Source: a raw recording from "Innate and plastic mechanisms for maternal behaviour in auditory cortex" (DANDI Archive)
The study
The authors image calcium in excitatory or inhibitory neurons of the auditory cortex of female mice while playing pure tones, recorded pup distress calls and calls morphed in tempo. They ask how much of the cortex's sensitivity to pup calls is innate, and how experience with pups and oxytocin shape it.

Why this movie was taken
It is one of many recordings made at successive stages of co-housing, not chosen for what it shows, and may be uneventful. NV25 is a virgin female C57BL/6 mouse co-housed with a mother and litter, tested for retrieval every 12 hours and imaged here when she had just begun to retrieve pups. Pure tones in half-octave steps were played; sound times are not stored. One grey panel shows in vivo two-photon imaging of a calcium indicator (not named) in inhibitory neurons; cells brighten as calcium rises with firing. The clip runs 0 to 59.14 s (232 frames, about 3.9 per second), from raw frames 75-308 of 1450. It is a running mean of 3 frames (0.8 s), lightly smoothed, at fixed contrast, so brief events are blurred in time. Motion and bleaching are uncorrected; shifts or focus changes can mimic signal changes. Scale and orientation are not recorded.

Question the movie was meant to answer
Do inhibitory neurons in auditory cortex change in brightness during a period of tone playback, and if so, which cells and when?

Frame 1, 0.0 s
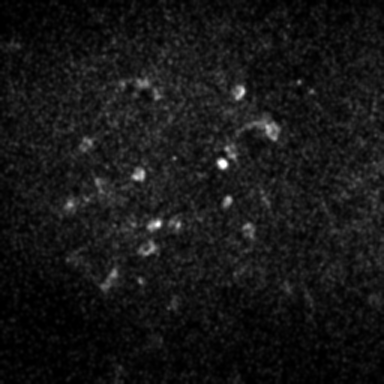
These are GABA-releasing interneurons of the auditory cortex, a minority scattered among excitatory neurons that carry no indicator here, so about fifteen to twenty labelled cell bodies stand apart in dark tissue. In other work, tones reach such cells through thalamic and local excitatory input; spikes open calcium channels, calcium binds the indicator, and fluorescence rises quickly then decays over a second or so. Their GABA release sharpens the tuning and timing of neighbouring excitatory cells, and reduced or rebalanced inhibition has been proposed to help maternal cortex respond to pup calls. Here half-octave tones probe which interneurons respond in a virgin female that has just begun retrieving.

Several somata are rings with dim centres, as expected when the indicator stays in the cytoplasm and out of the nucleus; one also shows a thick, curved process, probably a proximal dendrite. The most intense cell is small and evenly filled. It could be firing strongly, but high expression, indicator in the nucleus, or poor health would look the same. Resting brightness varies widely between cells, and one frame cannot separate activity from expression or focal depth. This frame is therefore a reference, not proof of a silent baseline, since tones may already be playing.

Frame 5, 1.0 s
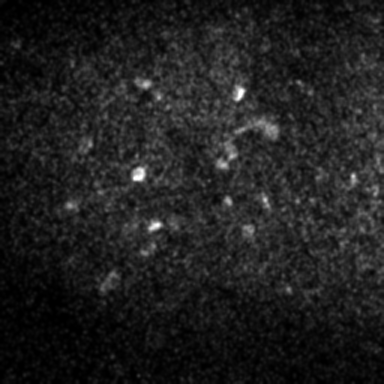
Calcium is beginning to rise together in the dendrites and axons of these interneurons. Diffuse signal between cells is flat for about 0.8 s and then climbs quickly, and the isolated cell left of the faded one brightens in the last quarter second, as the short neurite-like segments do. A shared volley of synaptic input, perhaps tone-driven, would load many neurites and some somata in this order. The upper cell brightens only modestly.

Before that rise, the most intense interneuron fades steadily, to about half its brightness by 1.0 s. Calcium clearing after earlier firing would fit. The lower-left ringed soma and the small cell near the lower ring also lose contrast, so a slight focus change probably contributes, perhaps from breathing or the animal shifting. The brighter haze then veils dim rings further, so their loss of outline is weak evidence for movement. Sideways position stays nearly constant.

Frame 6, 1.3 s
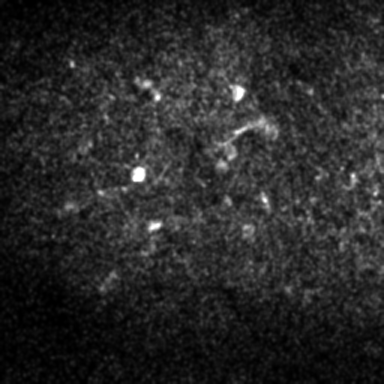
Calcium is rising steeply in the isolated interneuron and in fine neurites across the field. Its soma stays in place with nearly the same outline while its dim centre fills in and the body reaches the display ceiling, so the true size of the rise is hidden. A burst of spikes would do this. The plane moving onto its cap is less likely, because diffuse signal has about doubled since 0.8 s, the curved process has become a thin, crisp line reaching toward the paired somata, and most somata have not moved.

The response is selective. The upper cell brightens and gains a short stub, and the radiating soma begins to brighten, while the elongated soma at the lower left and the soma of the curved process gain nothing above the haze. Different input or tuning could separate them, although a small depth change may add to the losses.

Fine, partly beaded segments appear around the isolated cell. They may be its dendrites carrying calcium, but none visibly joins the soma.

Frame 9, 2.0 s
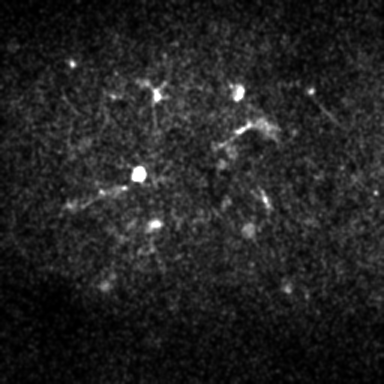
The calcium rise has now filled more of the interneuron network and is starting to fade from the finest processes. Diffuse signal peaked near 1.5 s and is already falling. Left of the upper cell, what looked like two blobs has become one bright soma with several processes radiating from it, including a thin one running down. Dendrites cannot grow this fast, so they either filled with calcium or came into focus. Filling is likelier, because soma and branches brighten together just after the diffuse signal, the lower ringed cell fills to an even disc, and the other somata neither shift sideways nor change more than the haze explains. The lower paired soma dims further, so a small focus change is not excluded.

The isolated interneuron stays at the display ceiling, so continued firing and slow indicator decay cannot be told apart. The beaded segments below it join into a nearly continuous neurite, brightest about 0.3 s after the diffuse signal. It ends close to the soma but does not visibly meet it, so it could belong to another cell.

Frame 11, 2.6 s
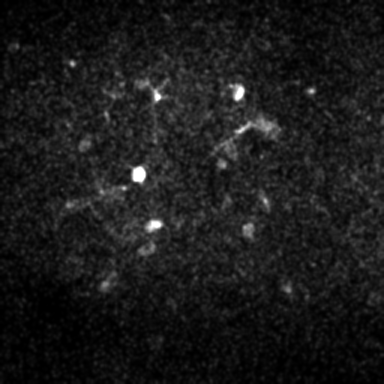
Calcium is clearing from the fine dendrites and axons of these interneurons while it lingers in some somata. Diffuse signal keeps dropping across the field, with a half-decay of about 0.8 s, and the neurite beside the isolated cell, the short segment on the right and the thin process near the upper-right cell all dim together. Thin processes have little volume for their membrane, so they generally clear calcium faster than somata, and the curved process, being thick, dims more slowly. As the haze thins, two faint somata on the left gain clearer outlines, so this sharpening need not mean that the imaged plane has moved.

The isolated interneuron stays at the display ceiling, as it has for over a second. Sustained firing or slow indicator decay would fit, but saturation would hide a partial decline. The bright soma below it widens and brightens modestly, perhaps a small calcium rise with a later peak than its neighbours. The different decay times of soma, thick process and diffuse signal are hard to explain by one movement of the tissue.

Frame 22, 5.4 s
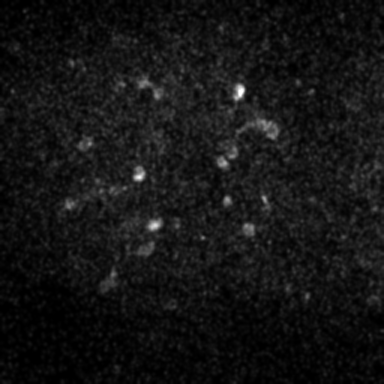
Calcium clears from the cells that fired, at different rates. The radiating soma loses its descending process first and is back near its starting brightness by about 4.4 s. The curved process dims more slowly, to near its first level by 5.4 s, while its soma regains a ring. The isolated interneuron leaves the display ceiling after about 3 s and fades over roughly two seconds, its dim centre returning as it does. This staggered decline fits calcium leaving compartments of different size and firing history better than a plane sliding back, which should dim them together.

The small soma below the pair is clear again by 3.1 s and persists, and the paired somata separate into two bodies. Part of this is the haze lifting, but the small soma also recovers in its own right, so a slight return of focus or a weak calcium rise is possible. The upper cell stays bright despite losing its stub. No soma shows a clear new calcium rise here.

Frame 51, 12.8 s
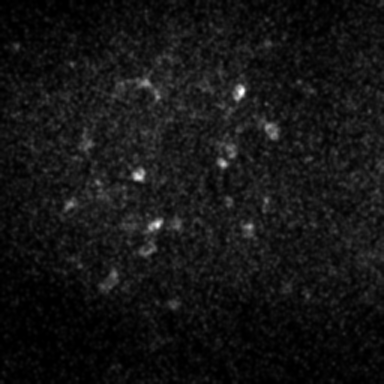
The lower of the paired interneurons gives the best candidate for a calcium rise in this interval. It brightens between 5.4 and 6.1 s while its touching partner does not, fluctuates without returning to its starting level until after 11 s, then dims by 12.8 s. The small soma below it rises at the same moment, and a faint rise in diffuse signal accompanies both. That is about five seconds after the first field-wide rise, so a weaker shared input, perhaps another tone, is possible, though no sound times are stored to test this. Position is steady, so firing is likelier than a sideways shift.

Two further rises follow. The isolated interneuron brightens by about half again and peaks near 10.8 s, then fades within a second. The soma below it dims, then brightens sharply and peaks near 11.8 s with a more elongated profile. Neither comes with diffuse signal, so these may be bursts of single cells, although a small depth change could add to the second as its right-hand neighbour weakens. The upper cell only fluctuates.

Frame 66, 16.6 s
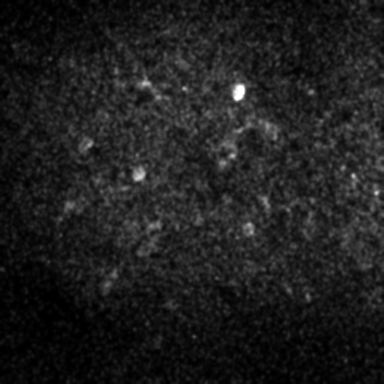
The upper interneuron gives the better case for a single-cell calcium rise. Its soma brightens progressively from about 14.8 s and fills evenly to the display ceiling by 16.6 s. Most of the rise comes before the wider tissue change, while the paired somata and other rings hold their outlines, so renewed firing is plausible.

The soma below the isolated cell dims mainly between 12.8 and 14.1 s while the ringed cell beneath it persists, which fits calcium clearing after activity.

From about 16.1 s a second field-wide calcium rise begins. Diffuse signal climbs by about half, the curved process reappears as an arch, and bright specks light up on the right, while somata do not jump sideways. Other tone recordings from this study show such rises on a timetable of about 5.1 s, and this one comes three such steps after the first. Tones presented at that interval are therefore a likely trigger. The isolated interneuron does not brighten clearly this time, as expected if different tones recruit different cells. The haze, rather than a new plane, probably explains why several lower rings lose definition.

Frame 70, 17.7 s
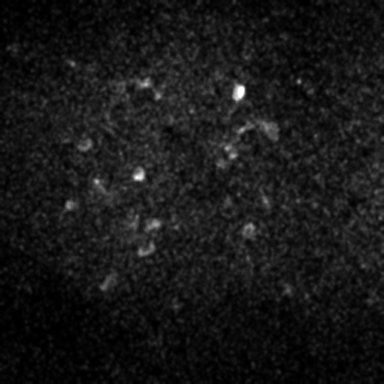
The field-wide calcium rise peaks near 16.9 s and clears within about half a second. Diffuse signal falls and the bright specks on the right vanish, while the curved process keeps brightening until 17.4 s. A thick dendrite lagging the diffuse signal in this way fits calcium entry and slower clearance, as after the first rise, whereas a moving plane would change both at once. As the haze thins, the lower-left somata regain firmer outlines. The paired somata remain patchy and the soma of the arched process is filled into a wedge, so a slight depth change may accompany the response.

The set of active cells differs from the first rise. The radiating soma stays dim and no arbor appears around it, and the isolated cell brightens little, mainly on its lower side. If these rises are tone responses, this is what frequency tuning of individual interneurons would produce.

Tones can also evoke brief whisker and body twitches in mice (PMC13326863), so arousal or movement could contribute. The upper interneuron stays at or near the display ceiling, consistent with lingering calcium or continued firing.

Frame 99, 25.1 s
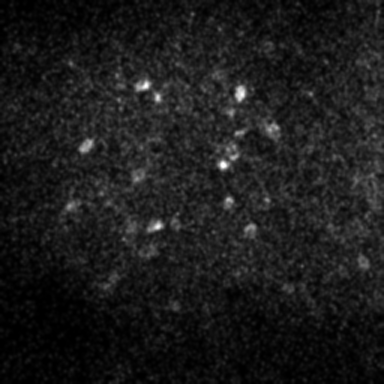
The tissue slides slightly from about 23 s, by roughly an eighth of a soma's width, so the brightening of several interneurons near the end cannot all be read as firing. A faint body appears far right, the leftmost soma sharpens into a ring and the lower ringed cell blurs. The radiating soma, the soma below the isolated cell and the lower paired soma brighten over the same second and a half. Unlike the earlier field-wide rises, this change brings a sideways shift and only a weak, slow rise in diffuse signal near 25 s.

The lower paired soma is the best candidate for real firing: it grows compact and intense by 25.1 s while its touching partner stays a dim ring. The small soma below joins it, as at 6.1 s, so shared input could recruit both.

The isolated interneuron, still a clear ring at 21.5 s, loses about half its signal, mostly during the slide, so focus explains this better than calcium clearance. The upper interneuron falls by more than a third between 17.7 and 24.3 s and then partly recovers, so it did not remain at the ceiling.

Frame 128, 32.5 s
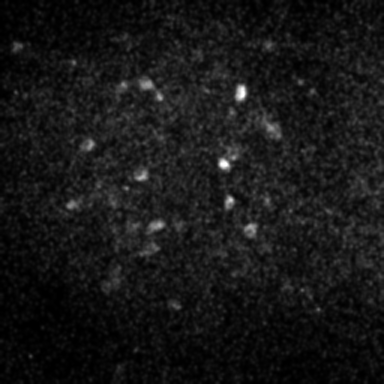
The lower paired interneuron and the small soma below it fire together in this interval's clearest calcium rise. Both brighten steeply from about 26.4 s and peak within 0.3 s of each other near 27 s. The soma of the curved process brightens too, the upper interneuron refills to the ceiling, and a small rise in diffuse signal peaks just before. The tissue is steady at its new position, and the touching partner and the lower ringed cell gain nothing at that peak, so shared firing is likelier than focus. The timing is five steps of about 5.1 s after the first field-wide rise, which suits a tone that drives these cells but little neuropil.

The two then part. The lower paired soma dips by 27.6 s and brightens again by 28.4 s, while the small soma simply decays, with a half-time near one second. They share input, yet one probably fires again alone.

The radiating soma, which had been rising since 25.1 s, peaks at 26.4 s and then dims, and the isolated cell slowly regains its ring. The curved process fades only by 32.5 s.

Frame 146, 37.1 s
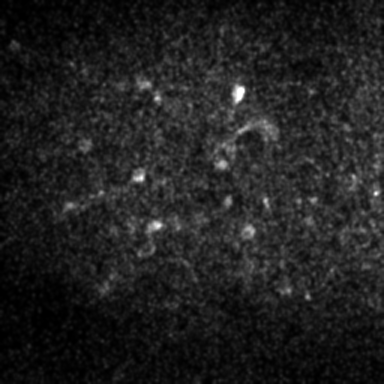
Another field-wide calcium rise begins at about 36.6 s, seven steps of roughly 5.1 s after the first. Diffuse signal climbs by more than half by 37.1 s, the curved process reappears as an arch, specks light up on the right, and a beaded neurite becomes clear from the lower-left soma toward the isolated cell. The tissue holds its position while this happens. The earlier large rises fit the same timetable, so repeated tones are a likelier trigger than recurrent brain displacement. The isolated and upper cells brighten with it, while the lower paired soma stays dim and so is not simply swept up in each response.

Earlier in the interval the tissue slid back by about an eighth to a sixth of a soma's width, between 32.5 and 34.1 s. The lower paired soma and the small soma below lose much of their brightness during that slide and keep dimming afterwards, so calcium clearance and focus both contribute. The soma below the isolated cell brightens over the same second and then holds steady, which suggests focus more than renewed firing.

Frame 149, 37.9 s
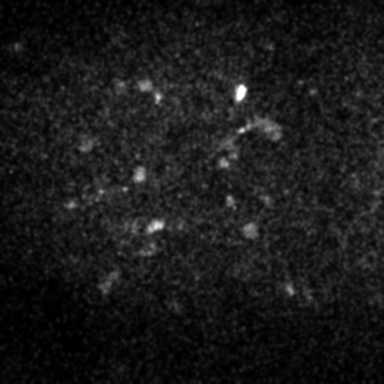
Calcium is clearing from the neuropil after this field-wide rise. Diffuse signal falls mostly after 37.4 s and the specks on the right fade, the brightest lasting until 37.6 s. The arched process peaks at 37.4 s and stays bright near its middle, and the beaded neurite is still bright at 37.6 to 37.9 s, so larger processes again lag the diffuse signal. The order repeats that of 16.6 to 17.7 s, as expected for a stereotyped response to a repeated stimulus.

The tissue also begins to slide sideways in the last half second, independently of the calcium rise, which started while it was steady. The change of the lower ringed cell to an even disc and the loss of the paired rings may owe something to this slide. A tone can make a mouse twitch (PMC13326863), so one stimulus could cause both.

The beaded neurite runs close to the isolated soma and then breaks into separate beads. It could be that cell's dendrite, but no clear junction appears. The isolated cell peaks at 37.4 s and dims by 37.9 s. The upper interneuron brightens to the display ceiling, so the size of its response is hidden.

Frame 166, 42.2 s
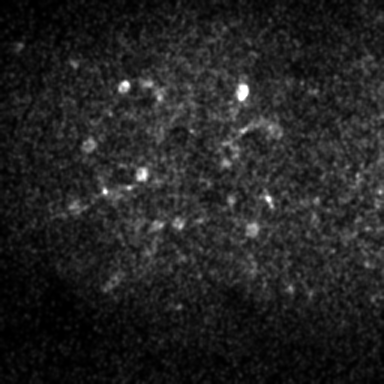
The small interneuron just left of the radiating soma gives the strongest candidate yet for a single-cell calcium rise. Barely visible through 39.9 s, it fills to the display ceiling by 40.7 s, peaks near 41.2 s and has dimmed by 42.2 s. The tissue jolts sideways by about a quarter of a soma at 40.2 to 40.7 s, and the lower ringed cell and the leftmost soma brighten briefly with it. Those two fall back as this cell goes on rising and then decays at a steady position, so the jolt alone is a poor explanation. It rises between steps of the 5.1 s timetable, so it was probably not locked to the same stimulus as the neuropil.

The soma below the isolated cell fades from 37.9 to 39.9 s, while the tissue is still sliding, so clearance and focus are confounded.

From 41.9 s diffuse signal rises broadly, the beaded neurite returns and a bright short segment appears above the ringed cell, with no new sideways shift. This is the next step after the 37 s rise, so the isolated cell's simultaneous brightening is probably calcium entering during a tone response.

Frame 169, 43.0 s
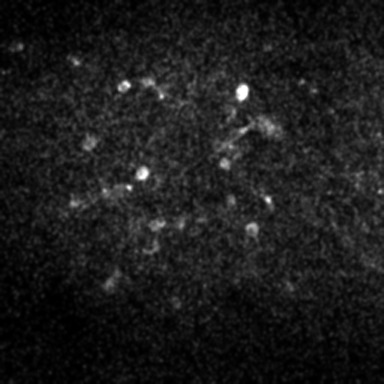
The field-wide calcium rise peaks near 42.5 s, about 5.1 s after the last, and is clearing by 43.0 s. A thin arched neurite between the radiating soma and the upper interneuron is traceable at 42.5 to 42.8 s and then lost, and a hooked one emerges beneath the soma below the isolated cell. The beaded neurite and the short segment above the ringed cell are as bright as at 1.5 to 2 s. Somata hold their positions, so fine processes filling with and losing calcium explain this better than a moving plane. The lower ringed cell regains its ring as the haze thins.

The isolated interneuron fills in by 42.8 s and stays bright as diffuse signal drops, much as at 1.3 s. The soma outlasting the neuropil is what slower somatic clearance after spiking would give. The radiating soma gains only a little and no dendritic arbor lights up around it, unlike at 2.0 s, so the two cells are recruited separately.

The small interneuron left of the radiating soma keeps its position and outline while its dim centre becomes clearer, consistent with continued clearance after its 40.7 s burst.

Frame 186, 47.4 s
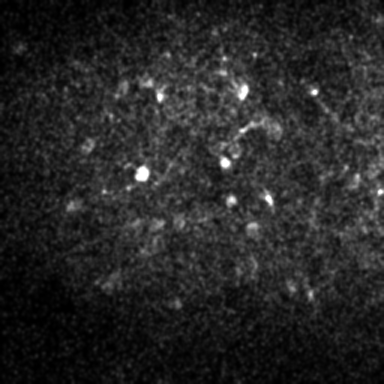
The lower paired interneuron gives its most convincing calcium rise so far. It brightens steeply between 44.5 and 45.1 s, nears the display ceiling by 45.8 s and stays there for over a second, while its touching partner remains a dim ring. Diffuse signal is low and the tissue steady, so this rise depends neither on a field-wide response nor on movement. Sustained spiking fits well. The small soma below brightens more gradually, peaking near 46.8 s, and the right-hand neighbour of the soma below the isolated cell brightens too, near 46.3 s. These cells probably share a source of excitation that is not locked to the 5.1 s timetable.

The isolated interneuron fades back to a dim ring by 45.8 s, then abruptly fills again by 47.4 s as diffuse signal, the curved process, the segment above the ringed cell and the specks on the right all return. Rises near 37.1, 42.2 and 47.4 s are about five seconds apart, and those at 1.5, 16.9 and 26.6 s fall on the same grid. A regular trigger, most likely the tones, now explains them better than brain motion alone.

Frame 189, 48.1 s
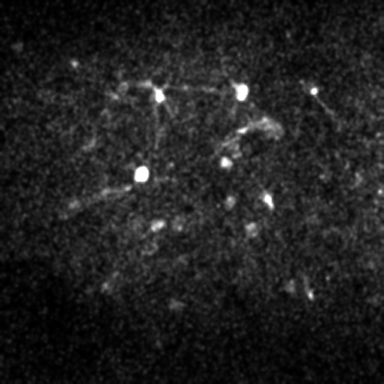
The radiating interneuron fires strongly with this field-wide calcium rise, filling its soma and much of its arbor. Its soma reaches the display ceiling by 47.9 s, and its descending process, a second oblique one and a beaded neurite reaching toward the upper interneuron emerge gradually, clearest at 48.1 s after the diffuse signal has peaked. The same arbor appeared in the same place at 2.0 s. Calcium loading soma and dendrites together is the simplest account. Beaded, smooth dendrites are typical of many cortical interneurons in other work. The isolated and upper interneurons sit at the ceiling, and the neurite beside the isolated cell becomes continuous. Little sideways shift accompanies this, although the upper paired ring breaks up, so a small depth change may add.

The small soma below the pair dims from its earlier peak by 47.6 s while the rest of the field brightens. That burst had begun before the response, so its calcium may simply be clearing, or new inhibition from active neighbours could help silence it. Its lower paired neighbour dims too, more modestly.

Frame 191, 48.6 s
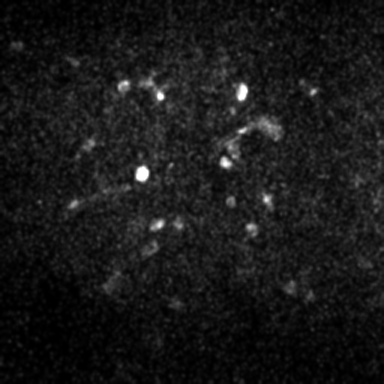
Calcium is clearing from the radiating interneuron's dendrites faster than from the somata. The beaded neurite toward the upper cell and both lower dendrites are mostly gone by 48.4 s, and the soma shrinks by 48.6 s. The upper-right cell dims and loses its process, and the segment above the ringed cell fades along with the diffuse signal. The isolated interneuron stays at the display ceiling while the neurite beside it dims, as after 2 s, which fits slower clearance in the larger soma. The curved process also persists, as a thick dendrite should.

The small interneuron left of the radiating soma brightens as a ring with a dim centre. At 40.7 s that cell filled evenly, so this may be a smaller calcium rise or simply its outline emerging as the haze and the neighbouring dendrites fade. A small focus change could add to it, but the sideways position is steady and most somata look as they did before the response.

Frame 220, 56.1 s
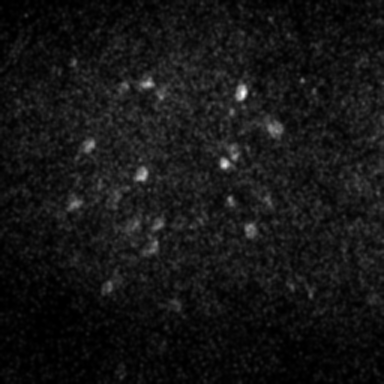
The small interneuron below the paired somata fires a burst while the tissue is fairly steady. It brightens by 49.9 s, fills evenly and peaks near 51 s, then is dim by 53.5 s, as calcium clearance after spiking would produce. The pair's lower cell rises more modestly and peaks about half a second earlier, and the right-hand neighbour of the soma below the isolated cell peaks then too, so the three again seem to share input. The lower ringed cell gains a little, which leaves room for a slight focus change.

The isolated interneuron falls from the display ceiling to a dim-centred ring by 49.9 s, at a pace close to that after its first rise, so calcium clearance is enough to explain it. The curved process fades over about two seconds. The upper interneuron also leaves the ceiling and shows a dimmer centre by 53.5 s, so its earlier brightness was not simply fixed high expression.

No field-wide rise appears near 52.7 s, the next step of the timetable. Several earlier steps were silent too, as expected if some tones do not drive this patch.

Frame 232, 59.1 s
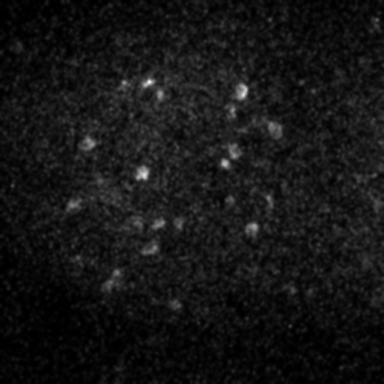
The lower paired interneuron probably fires another short burst. Its compact soma brightens from 57.1 s, peaks evenly filled near 57.6 s and has clearly dimmed by 59.1 s, while its touching partner shows no matching rise. The small soma below peaks more weakly at about the same time, and diffuse signal rises faintly near 57.6 s. That moment falls on the 5.1 s timetable, so this is probably a weak response to a tone, like that at 6.1 s, which involved the same two cells.

The leftmost soma brightens as a sharp ring at 57.1 to 57.6 s and then softens, and the small cell left of the radiating soma briefly shows a ring, so a slight focus change may accompany it. The curved process does not return as an arch.

Across the clip, interneurons behave in two ways. Neuropil, the isolated cell, the radiating cell and the upper cell join field-wide rises that keep a regular beat and are probably tone-evoked. The lower paired cell and two small somata also fire at other moments, with no visible link to that beat. The link to sound rests on the timing alone, because tone times are not stored.

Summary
Auditory cortex interneurons receive thalamic and local excitation, and their GABA shapes when and how selectively neighbouring excitatory cells fire. Spiking admits calcium, so the indicator brightens the cytoplasm and then fades. Here activity took two forms. Brief field-wide calcium rises, peaking near 1.5, 16.9, 37.1, 42.5 and 47.6 s with weaker ones near 6.1, 26.6 and 57.6 s, lit diffuse neurites first and then the curved process and selected somata. Diffuse signal halved within 0.5 to 0.8 s, while the isolated interneuron took one to two seconds. Between and sometimes during these rises, a few cells fired on their own schedule: the lower paired interneuron (strongest at 45 to 47 s), the small soma below it (near 27, 46.8 and 51 s) and the small cell left of the radiating soma (near 41 s). The upper interneuron brightened repeatedly, from 14.8 s, near 27 s, from 37 s and at 48 s, and dimmed in between.

True sideways shifts of the tissue occurred near 23 to 26, 32.5 to 34 and 37.5 to 41 s, and make brightness changes at those times less certain. They do not account for most of the field-wide rises, during which somata largely kept their places and outlines.

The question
Yes, inhibitory neurons change brightness, and part of the change is probably tone-evoked. The field-wide rises fall on a grid of about 5.1 s. A second tone recording from this mouse, taken over four minutes later, keeps the same beat and phase, as does a tone recording from another mouse; a third mouse gives a weaker match, and a pup-call recording from this mouse does not show it. Four of the twelve grid steps in this clip bring no clear field-wide rise, as expected if tones differ in how well they drive this patch. Neuropil follows the grid most clearly, with the isolated cell (1.5, 37.4, 42.8 and 47.6 s), the radiating cell (1.5 to 2 and 48 s), the curved process and several neurites joining particular steps. The lower paired cell and the two small somata change convincingly but are not reliably locked to the grid. Saturation hides the size of the largest responses. Sound times are not stored, so the link to tones is inferred from timing, and which tone drove which cell is unknown.

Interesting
1. Different steps recruit different cells. The isolated and radiating interneurons both fire strongly at 1.5 and 47.6 s, mainly the isolated one of the two at 42.5 s, and neither clearly at 16.9 s, when diffuse neurites and the curved process respond. Frequency tuning of single interneurons would produce this. I am fairly sure of the selectivity and unsure of its cause. The logged tone order and repeats of each tone would test it.

2. The lower paired cell, the small soma below and the right-hand neighbour of the soma below the isolated cell rise and fall together through much of the clip (correlations near 0.6), while the pair's touching partner shows no matching bursts. They could be one interneuron subtype sharing excitation or coupled electrically. I am moderately sure, because a shared focus change could mimic it and the partner may simply carry little indicator. Volumetric imaging with subtype staining, then paired recordings, would test this.

3. Tones can trigger whisker and whole-body twitches in mice (PMC13326863), so a regular beat could reflect hearing, movement or arousal. The fast neuropil rise and slower somatic decay indicate calcium rather than displacement, but not what drove it. Face video, logged tones and a calcium-insensitive reference fluorophore would separate these possibilities.

